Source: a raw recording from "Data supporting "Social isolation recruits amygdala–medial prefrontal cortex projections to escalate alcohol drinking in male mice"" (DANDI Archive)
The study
The authors image neurons of the basolateral amygdala (BLA) or medial prefrontal cortex in male mice, before or during social isolation, in a cued drinking task and a resident-intruder task. It asks how isolation and the BLA-prefrontal pathway affect alcohol drinking and neural responses to alcohol and social contact.

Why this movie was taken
It is one of many resident-intruder recordings, made before and after 14 days of isolation, with or without optogenetic stimulation of BLA terminals. Here freely moving C57BL/6J male M2-1 is in its home cage after isolation, on a no-stimulation day. An unfamiliar juvenile was added roughly 60 s before the clip and stays throughout; contact times are not stored. A head-mounted one-photon miniscope images prelimbic cortex through a GRIN lens. GCaMP7f brightens when a neuron is active; BLA cells carry Chrimson, not driven here. Left: background-filtered fluorescence, fixed contrast. Right: rise above each pixel's 25th percentile in the clip (a difference, not dF/F). 200 frames, each averaging 3 raw frames, about 0.3 s apart, cover 59.7 s of a longer recording. No motion or bleaching correction was added; no scale; the view may be rotated or mirrored. The behaviour is not shown.

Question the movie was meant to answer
Do prefrontal neurons change their calcium activity while the isolated mouse is with a juvenile, and if so, where and when?

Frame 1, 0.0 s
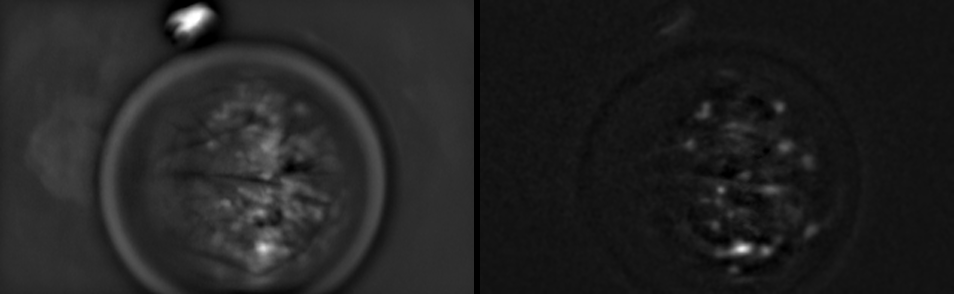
Prelimbic neurons lie beneath the GRIN lens, mostly pyramidal cells in other work, working within local circuits that inhibitory interneurons restrain. They receive input from the BLA, whose Chrimson is not stimulated here; in other work blue imaging light evoked only minimal currents from BLA terminals in another target [PMC6066578], so activity most likely arises from the animal's own state and behaviour. When a neuron fires, calcium enters through voltage-gated channels and binds GCaMP7f; fluorescence rises quickly and decays over roughly a second or longer, so each transient reports a recent burst of spikes rather than single ones. The recording asks whether these cells change their firing while an isolated male shares his cage with a juvenile, already present for about a minute.

The population is already sparsely active: roughly a dozen compact, soma-sized spots stand above their own low level, scattered on both sides of a dark, probably blood-filled vessel crossing the tissue. The strongest signal comes from one cell or tight cluster on one side of the vessel (the near side), about halfway between the lens centre and its rim, with a weaker neighbour beside it, while most of the tissue stays near baseline. Elongated streaks along the vessel probably reflect slight brain displacement rather than firing. One frame cannot show whether the active cells are rising or decaying, and without contact times none can be called socially driven.

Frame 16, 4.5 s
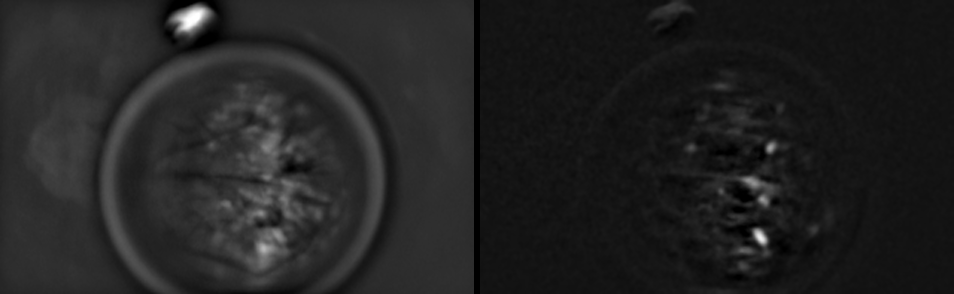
Activity passes from one small set of prelimbic neurons to another, rather than rising across the population. The near-side cell or cluster that dominated at the start fades over about four seconds as its calcium is cleared, which suggests its firing slowed or stopped. Beside it, a distinct neuron begins to brighten by 0.6 s, is strong by 2.4 s and stays bright, so it is probably still spiking rather than decaying from one brief burst. Across the vessel, another cell switches on between 1.5 and 2.4 s, peaks near 3.0 s and then dims. By 3.6 s a diffuse signal appears next to the vessel, with a compact cell beside it at 4.5 s, while several initially active cells have faded.

The vessel streaks fluctuate and nearly vanish at 3.6 s while the two bright cells persist, so displacement alone does not explain them. Staggered onsets could reflect different inputs or local inhibition; any link to the juvenile is untested here.

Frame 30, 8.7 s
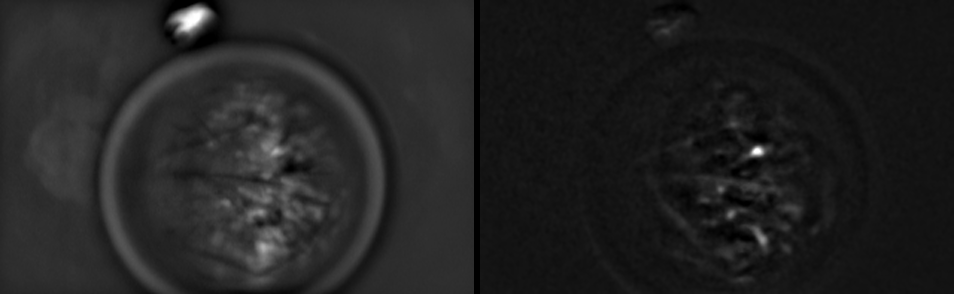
The active set keeps turning over: near-side prelimbic neurons wind down while a cell across the vessel fires strongly. One near-side neuron switches on between 4.5 and 5.1 s, peaks around 5.4 to 5.7 s and has lost about half its signal by 8.7 s; a small neighbour rises more slowly, peaking around 6.6 to 7.2 s. The long-active near-side neuron dims only gradually, taking about six seconds to lose its last 40 percent, so its firing probably tapered rather than stopped abruptly.

Across the vessel, the earlier active cell fades as a separate neuron beside it brightens from about 7 s and becomes the strongest signal by 8.7 s, probably through a fresh burst. Its faint tail lies where a diffuse signal had appeared by about 6 s, before this cell fired and while the tissue was nearly still, so it is probably an out-of-focus neighbour, though a dendrite could contribute. Neighbours trading activity fits separate inputs or local inhibition, but does not show that one silences the other.

The diffuse signal beside the vessel, noted earlier, weakens and then returns as a streak, so it is probably partly displacement, as are the curved lines at 8.7 s.

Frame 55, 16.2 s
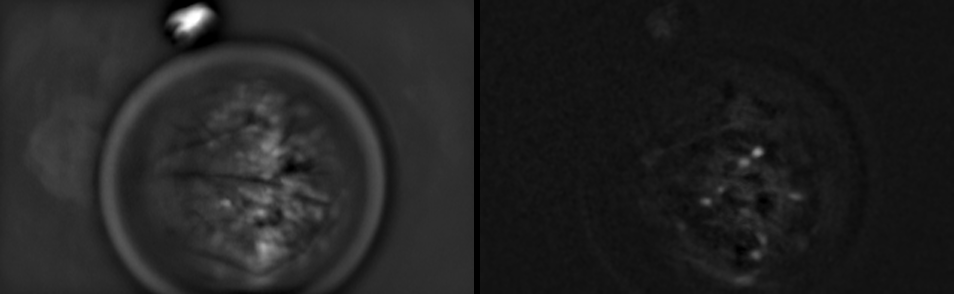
Prelimbic activity stays sparse, with repeated firing in one neuron and staggered recruitment of others. The strong cell across the vessel loses about a third of its signal between 8.7 and 11.7 s, then brightens again at 12.0 to 12.6 s to about four fifths of its first peak before declining slowly to 16.2 s. A renewed rise like this points to a second burst, so its long response is probably built from repeated excitation rather than one event. Its immediate neighbour emerges at 13.8 s and strengthens by 15.0 s, so the two overlap rather than simply exchanging activity, which weakens a mutual-silencing explanation.

On the near side of the vessel, one neuron appears around 11.1 to 12.6 s beside an already active cell and outlasts it. Farther from the vessel, the elongated signal, probably the long-active neuron, continues fading while a separate cell beside it switches on by 13.8 s.

The strong cell's tail has gone by about 10 s while its soma stays bright, as a separate, short-lived neighbour's signal would. Most streaks weaken too, as the tissue returns nearer its usual position. Without contact times, the juvenile's role remains unknown.

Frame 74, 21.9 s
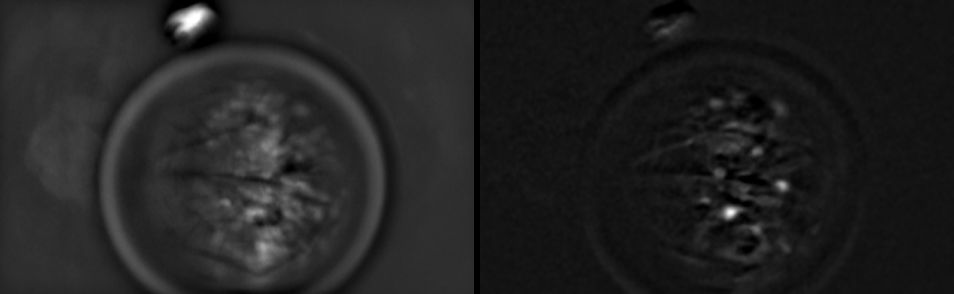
Prelimbic activity hands over to a different set of neurons after a short lull. The long-active cell across the vessel keeps dimming but remains visible, while its neighbour fades by about 19 s. Because the two overlapped and then declined at different rates, they probably do not share a single drive.

Recruitment then resumes in steps. Farther out on that side, two softer spots, probably out-of-focus somata, emerge by about 19.2 s. A cell beside the vessel appears by 20.1 s, peaks near 20.7 to 21.0 s and starts to decay. On the near side, the neuron that fired near 5 s is faint at 21.0 s and the strongest by 21.9 s, a rise fast enough for a fresh spike burst; the circuit is re-engaging an earlier member as well as adding others. Such close onsets could reflect a shared change in input or arousal.

From about 21.6 s the vessel and surrounding tissue shift slightly together, by much less than a cell's width, perhaps from head movement. The first onsets precede this shift and the compact cells are too bright for it, so displacement alone does not explain them. The juvenile's role remains untested.

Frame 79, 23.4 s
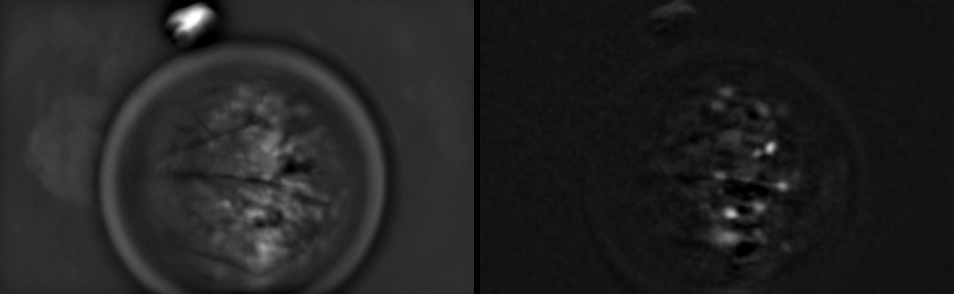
Recruitment continues across the prelimbic field as earlier members fire again, while cells activated around 21 s wind down. Across the vessel, the neuron that fired near 3 s is faint at 22.5 s and climbs steadily to become the strongest cell there by 23.4 s, beside the dimmer cell that had dominated from 8.7 s. This rise over about a second suggests continued spiking, because one brief burst would normally peak sooner. On the near side, a second neuron emerges between 22.5 and 22.8 s, then levels off. The strong cell near it and the one beside the vessel both dim gradually, consistent with calcium clearance as firing slows.

The whole-field shift largely resolves at 23.1 s. The streaks disappear but these compact cells persist, which supports real activity. A broad, soft glow farther from the vessel appears at about 23 s and strengthens, perhaps from out-of-focus neurons or neuropil; its onset coincides with the tissue returning, so it is less certain. Near-simultaneous onsets on both sides fit a shared input, but two cells cannot establish one.

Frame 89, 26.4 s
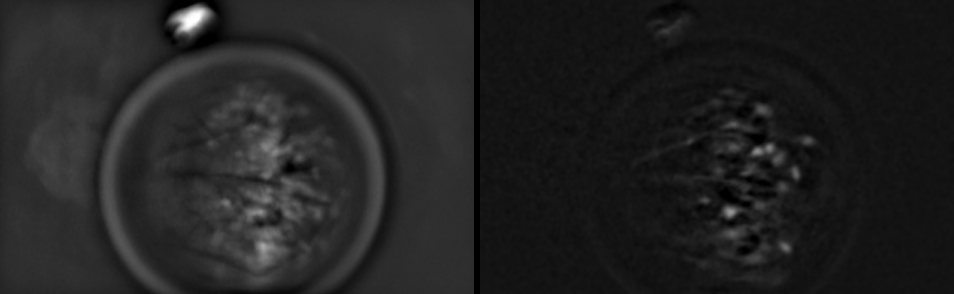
Recruitment spreads to prelimbic neurons farther out in the field, while most cells that fired around 21 to 23 s wind down. Beyond the vessel, two neurons emerge at about 24.0 s, strengthen by 24.3 to 24.9 s and remain visible at 26.4 s; this fits a burst followed by some continued spiking. Farther out on the near side, another switches on by 24.9 s and a small cell follows at 25.5 s, so the onsets are staggered rather than one synchronous population burst.

In the adjacent pair across the vessel, the stronger neuron fades as its dimmer partner fires again, overtaking it by 25.5 s. Both stay active, so separate inputs explain this better than mutual silencing. A softer neighbour appears by 26.4 s, but streaks have returned with tissue displacement, so its onset is less certain.

The broad glow persists at 24.3 s, when streaks are minimal, which makes out-of-focus neurons or neuropil likelier than displacement; it then fades. Nothing here ties the recruitment to the juvenile.

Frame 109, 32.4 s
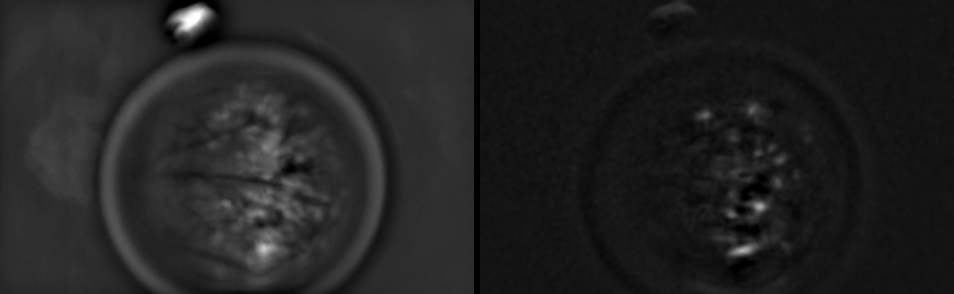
Prelimbic activity becomes dominated by one prolonged near-side response while most cells recruited earlier wind down. Two soft near-side spots close to the vessel first join at 27.0 s and then fade slowly. Farther out, an elongated signal emerges by 28.5 s, is strong by 29.4 s and stays bright to 31.8 s, before dimming by 32.4 s. It occupies the site that dominated at 0 s, so the same cell or cluster is probably firing again; it persists when streaks are minimal, so sustained spiking explains it better than displacement. Its shape could be two unresolved cells. A compact neighbour, already active from about 21 s, brightens again to a peak around 28.5 s and then fades.

Across the vessel, the soft neighbour that was uncertain at 26.4 s strengthens at 27.0 s and outlasts the streaks, so it is probably a real neuron. It and the adjacent pair then dim over several seconds, as if excitation is tapering. Farther out on that side, a cell switches on by 31.5 s. A compact spot near the vessel doubles by 32.4 s, more than the slight renewed displacement would produce, so a fresh burst is likely. The juvenile's role remains untested.

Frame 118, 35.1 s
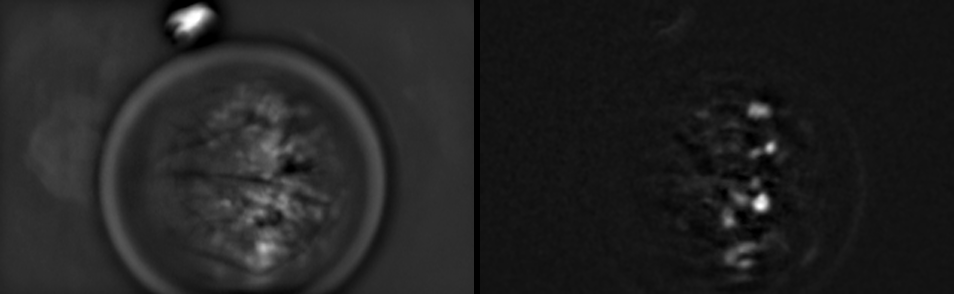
Several prelimbic neurons on both sides of the vessel now fire within about a second of one another, the most clustered recruitment so far. The near-side spot beside the vessel steps up again by 32.7 s, dims slightly to 33.9 s, then jumps at 34.2 to 34.5 s as a second neuron joins at its edge and strengthens to 35.1 s. The strongest signal at 35.1 s is therefore probably two adjoining cells with fresh bursts, rather than one cell slowly accumulating calcium. A near-side neighbour appears by 33.6 s and strengthens through 34.8 s.

Across the vessel, one cell switches on at 33.3 s, and its partner, faint at 34.2 s, outshines it by 34.8 s; both have fired before. Farther out, an active spot brightens and broadens as an adjacent cell joins, while another nearby fades. Such close onsets fit a shared input or arousal change; the tissue moves only slightly, so displacement adds little to the rise.

The prolonged near-side response keeps dimming. Thin curved bands appear beside it and remain when the tissue is nearly still, so they may be other cells or processes rather than displacement alone. No contact times link this to the juvenile.

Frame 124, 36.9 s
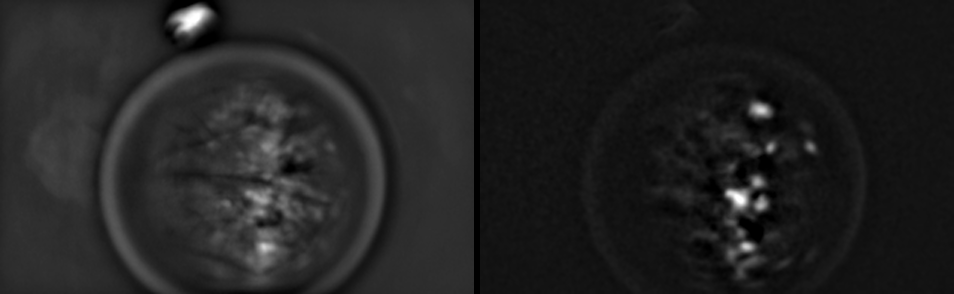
Within the active group beside the vessel, the neurons that peaked around 35 s wind down as a neighbour takes over, and from about 36.3 s a wider recruitment begins. The first pair dims steadily after 35.4 s, consistent with calcium clearance as spiking slows. The neighbour, diffuse at 35.1 s, becomes compact by 36.0 s and is the strongest signal by 36.6 to 36.9 s; its climb over more than a second suggests repeated spiking. From 36.3 s it lengthens toward the vessel, most likely as an adjoining cell joins, though a proximal dendrite could contribute. A third cell nearby fades, so members of this local group are not firing in step.

Over the same half second, cells well apart brighten together: an outer near-side cell restarts, the far bright cell across the vessel climbs again, and a previously quiet neuron nearer the lens rim, on from 36.0 s, strengthens. At 36.9 s a compact cell by the vessel flares while the tissue is nearly still, so a burst is likelier than displacement. Onsets this spread out fit a shared input or arousal change. The dark patches deepening beside bright cells are not evidence of inhibition, since background filtering produces them.

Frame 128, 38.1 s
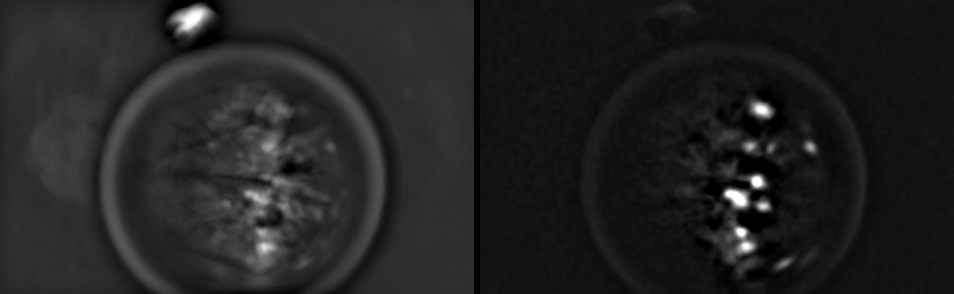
Prelimbic activity surges, as neurons on both sides of the vessel join cells that are still active. The compact soma by the vessel more than doubles between 36.9 and 38.1 s, and its elongated neighbour keeps brightening, suggesting continued spiking. The pair that had been winding down since 35.4 s stops dimming on one side and recovers slightly by 37.8 s, perhaps with renewed firing.

On the outer near side, a faint neuron rises sharply, nearly fourfold by 38.1 s, as the cell beside it strengthens. Across the vessel, a diffuse spot becomes a compact cell by 37.5 s while its immediate neighbour fades; the farther bright cell climbs too.

The lens rim brightens on all its visible sides as the cells rise, while the tissue barely moves and the vessel keeps its contrast. That fits a broad rise in fluorescence beneath the lens rather than a tissue shift, probably from neuropil and out-of-focus neurons, although blood-flow changes also alter such background in other recordings [PMC5871355]. Close onsets with a broad rise fit a shared input or arousal change, but the opposite trends show the population is not uniformly driven. Without contact times, the juvenile's role remains unknown.

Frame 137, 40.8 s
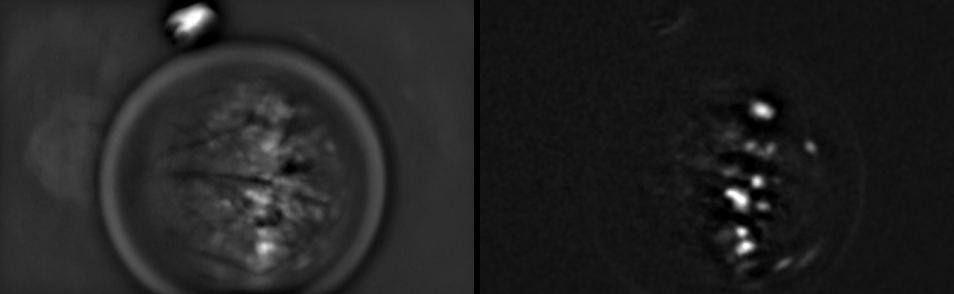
The prelimbic surge peaks around 38.4 to 39.3 s and then begins to wane, with no wave of new recruitment. The display saturates, so the brightest cells look steadier than they are: by 40.8 s the compact soma by the vessel has lost about 40 percent of its peak, the inner cell of the outer near-side pair over a third, and the elongated signal about a quarter to a third, while the far bright cell and the outer cell of the pair lose about a fifth. Firing therefore probably tapers at different rates rather than holding a plateau. The cell that had briefly recovered fades again, as if its renewed excitation was short-lived.

Across the vessel, the weaker of two neighbouring cells strengthens by 39.0 s to approach its partner, while the cell nearer the rim slowly fades. The outer cell of the near-side pair broadens by 39.0 s as an adjoining site brightens.

Displacement streaks peak around 39.9 s and largely clear by 40.8 s. The main cells survive this, so the surge was not just a tissue shift; the rim dims along with the cells, as expected if the broad background falls too. The diffuse signal that appears beside the vessel at 39.0 s stretches with the streaks and then weakens, so it is less certain.

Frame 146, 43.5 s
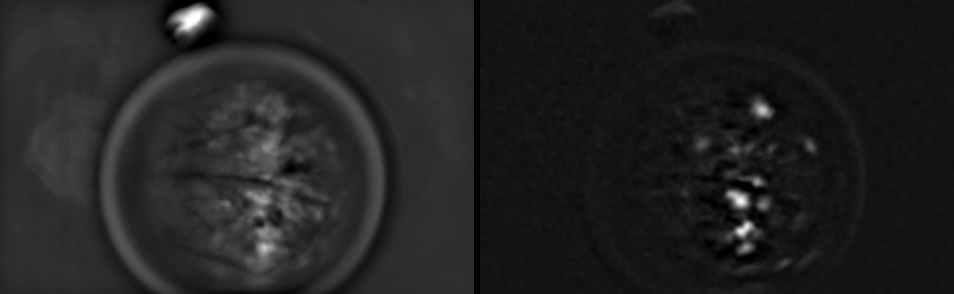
The clustered prelimbic activity continues to wane at different rates while a few cells start firing again. The far bright cell across the vessel, the compact soma beside the vessel and the outer cell of the near-side pair all dim gradually over about three seconds. This is slower than decay from one burst, so their spiking probably tapers as excitation falls. The elongated signal beside the vessel splits: one end dims only slightly while the end nearer the vessel loses more than a third, so it contains more than one cell.

Against this decline, the inner cell of the near-side pair fades until about 42.3 s, then its signal brightens and broadens from 42.6 s as an adjoining neuron joins it. Across the vessel, a soft spot emerges at 42.6 s and strengthens, perhaps an out-of-focus soma. The cell beside the elongated signal broadens and recovers slightly by 43.5 s, but vessel and background texture also shift, so this is less certain. Such mixed trends argue against uniform bleaching or focus loss and fit separate inputs; the juvenile's role remains unknown.

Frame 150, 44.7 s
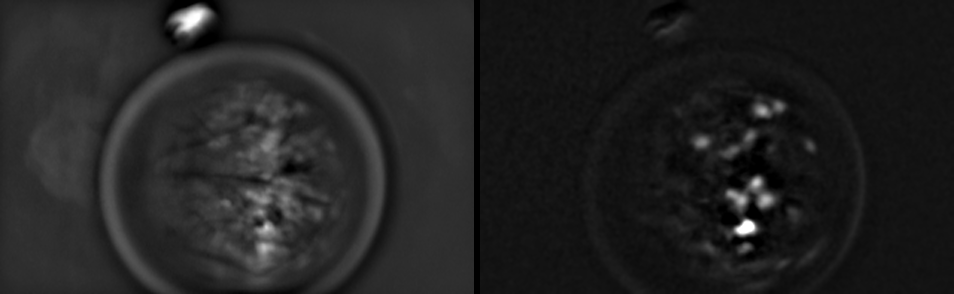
Prelimbic activity builds again in several neurons as others wind down. In the inner part of the near-side pair, the adjoining neuron suspected at 43.5 s now drives the rise: its side of the two-lobed signal brightens first, from 43.8 s, and the pair becomes the strongest signal in the field by 44.1 s. A rise this fast fits a fresh spike burst, while the outer cell keeps dimming.

The elongated signal beside the vessel finally fades, but the signal next to it brightens steadily, making its doubtful recovery at 43.5 s likelier to be real. The compact soma by the vessel also recovers. Across the vessel, a cell beside the slowly dimming far cell emerges at 43.8 s and strengthens through 44.4 s, at a site that was also active near 20 s, and the soft spot keeps growing.

These onsets precede a slight sideways tissue shift at 44.7 s, which leaves the diffuse signals between soft spot and vessel uncertain; the dark patches beside bright cells are expected from background filtering. Clustered onsets could reflect shared input; the opposing declines argue against uniform drive.

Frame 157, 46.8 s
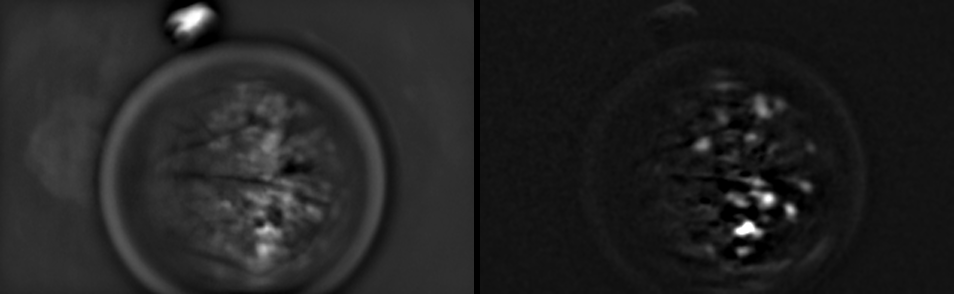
Prelimbic firing shifts within the group beside the vessel and draws in a neighbour, while cells across the vessel wind down. One neuron in the group sharpens and brightens from 44.7 to 45.9 s, then dims only slightly, as the compact soma next to the vessel and the group's third member fade. Just beyond it, a neuron that was barely visible at 44.7 s climbs through 45.9 s and stays bright, so both probably keep spiking after their initial rise. The near-side pair looks steady only because the display saturates: it peaks at 45.3 s and loses about a sixth by 46.8 s, as a further adjoining neuron switches on from 46.5 s.

Across the vessel, the far pair dims gradually and the soft spot weakens slightly after 45.9 s, consistent with excitation tapering. Of the diffuse signals doubted at 44.7 s, one becomes compact at 45.0 s, probably a real neuron, then fades; the other dissolves.

A spot emerging along the vessel from 46.2 s coincides with a darkening vessel and renewed streaks, so displacement could contribute. The local, opposing trends again favour selective input over uniform drive.

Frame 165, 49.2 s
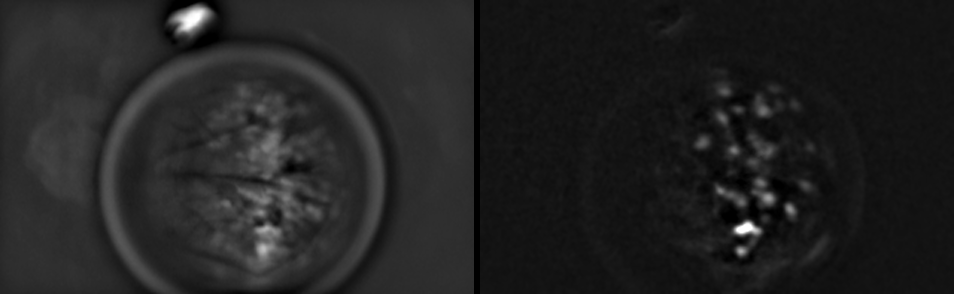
Prelimbic activity slowly winds down beside the vessel, while several neurons across it brighten almost together. The strong cell in the vessel-side group and the neighbour recruited after 44.7 s dim gradually over two seconds, slower than decay from one burst, so their firing probably tapers. The near-side pair looks intense but falls by about a quarter, hidden by display saturation. The small cell beyond it becomes compact and brighter by 47.7 s, at the site that dominated at 0 s and again near 30 s, so the same cell is probably re-engaged; a faint curved link between them could be a process or another adjoining cell.

Across the vessel, a compact cell, a broader cluster and two farther spots emerge between 47.1 and 47.7 s, then hold or fade slowly. The lens rim brightens on all visible sides at the same moment while the tissue moves little, so a shared rise in input is likelier than cells merely unmasked by returning tissue. The spot along the vessel outlasts the streaks and is probably a real neuron.

At 48.9 to 49.2 s the dimmer elongated signal in the vessel-side group extends outward, as a small cell active earlier, at about 6 to 16 s, starts firing again.

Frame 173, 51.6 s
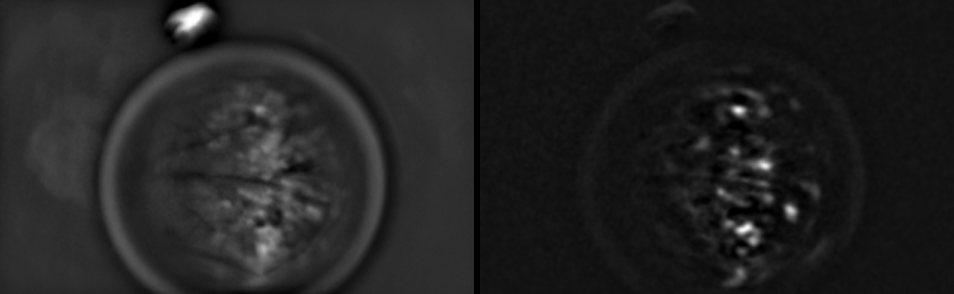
Prelimbic activity shifts to a few freshly recruited neurons on both sides of the vessel while the vessel-side group keeps winding down. Across the vessel, a compact cell already active since about 47 s brightens to a peak around 50.1 to 50.4 s and then dims only slightly. Farther out, a neuron that was faint until 50.7 s is bright by 51.3 s and stronger still at 51.6 s, fast enough for a new spike burst. The outlying cell recruited after 44.7 s reverses its slow decline from 50.7 s, probably as renewed excitation restarts spiking. The strong cell beside it dims and the inner end of the elongated signal fades, but the small cell at its outer end peaks near 49.8 s and stays visible, so the extension seen at 49.2 s was a genuine recruitment.

A signal next to the vessel also grows, but it begins stretched among streaks, so displacement may contribute. The near-side pair has been dimming steadily, losing about a third over these seconds, so its firing is really tapering; its change of outline from 51.0 s comes as a separate cell beside it switches on. These selective rises fit separate inputs; the juvenile's role remains untested.

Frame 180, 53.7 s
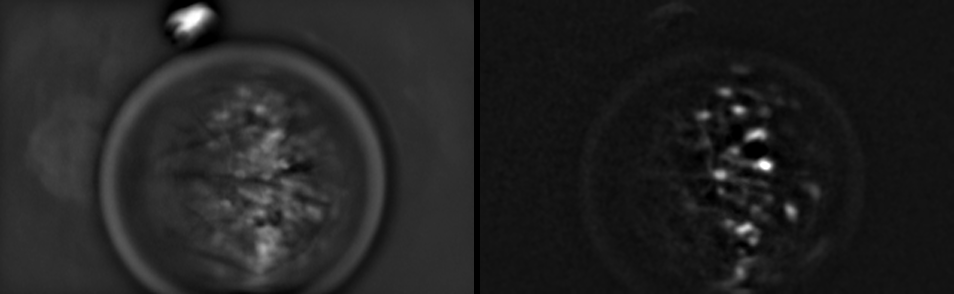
Prelimbic recruitment resumes across the vessel, while the near-side pair and the outlying cell restarted after 50.7 s wind down. The signal next to the vessel, doubtful at 51.6 s, becomes compact, nearly doubles to a peak around 53.1 s and stays bright, so a real neuron with sustained spiking is now likelier than displacement; its tail may still be a vessel streak.

Farther out, an arc-shaped signal is faint at 53.1 s and strong by 53.7 s, as two more distant cells brighten over the same period. Another neuron near the vessel emerges at 53.4 s and sharpens by 53.7 s. These close onsets, with the lens rim brightening broadly again, suggest fresh bursts under a shared rise in input, but the far cell that was bright at 51.6 s dims, so recruitment is selective.

The vessel loses contrast by 53.7 s although the tissue moves little sideways, so a brief focus change may exaggerate the latest rises. A thin line runs between the new cell and one of the distant cells just as both brighten, so a neurite filling with calcium is possible, though a tissue edge is not excluded. The dark patch deepening beside the arc lies between bright cells, where background filtering is expected to darken it, and does not demonstrate inhibition.

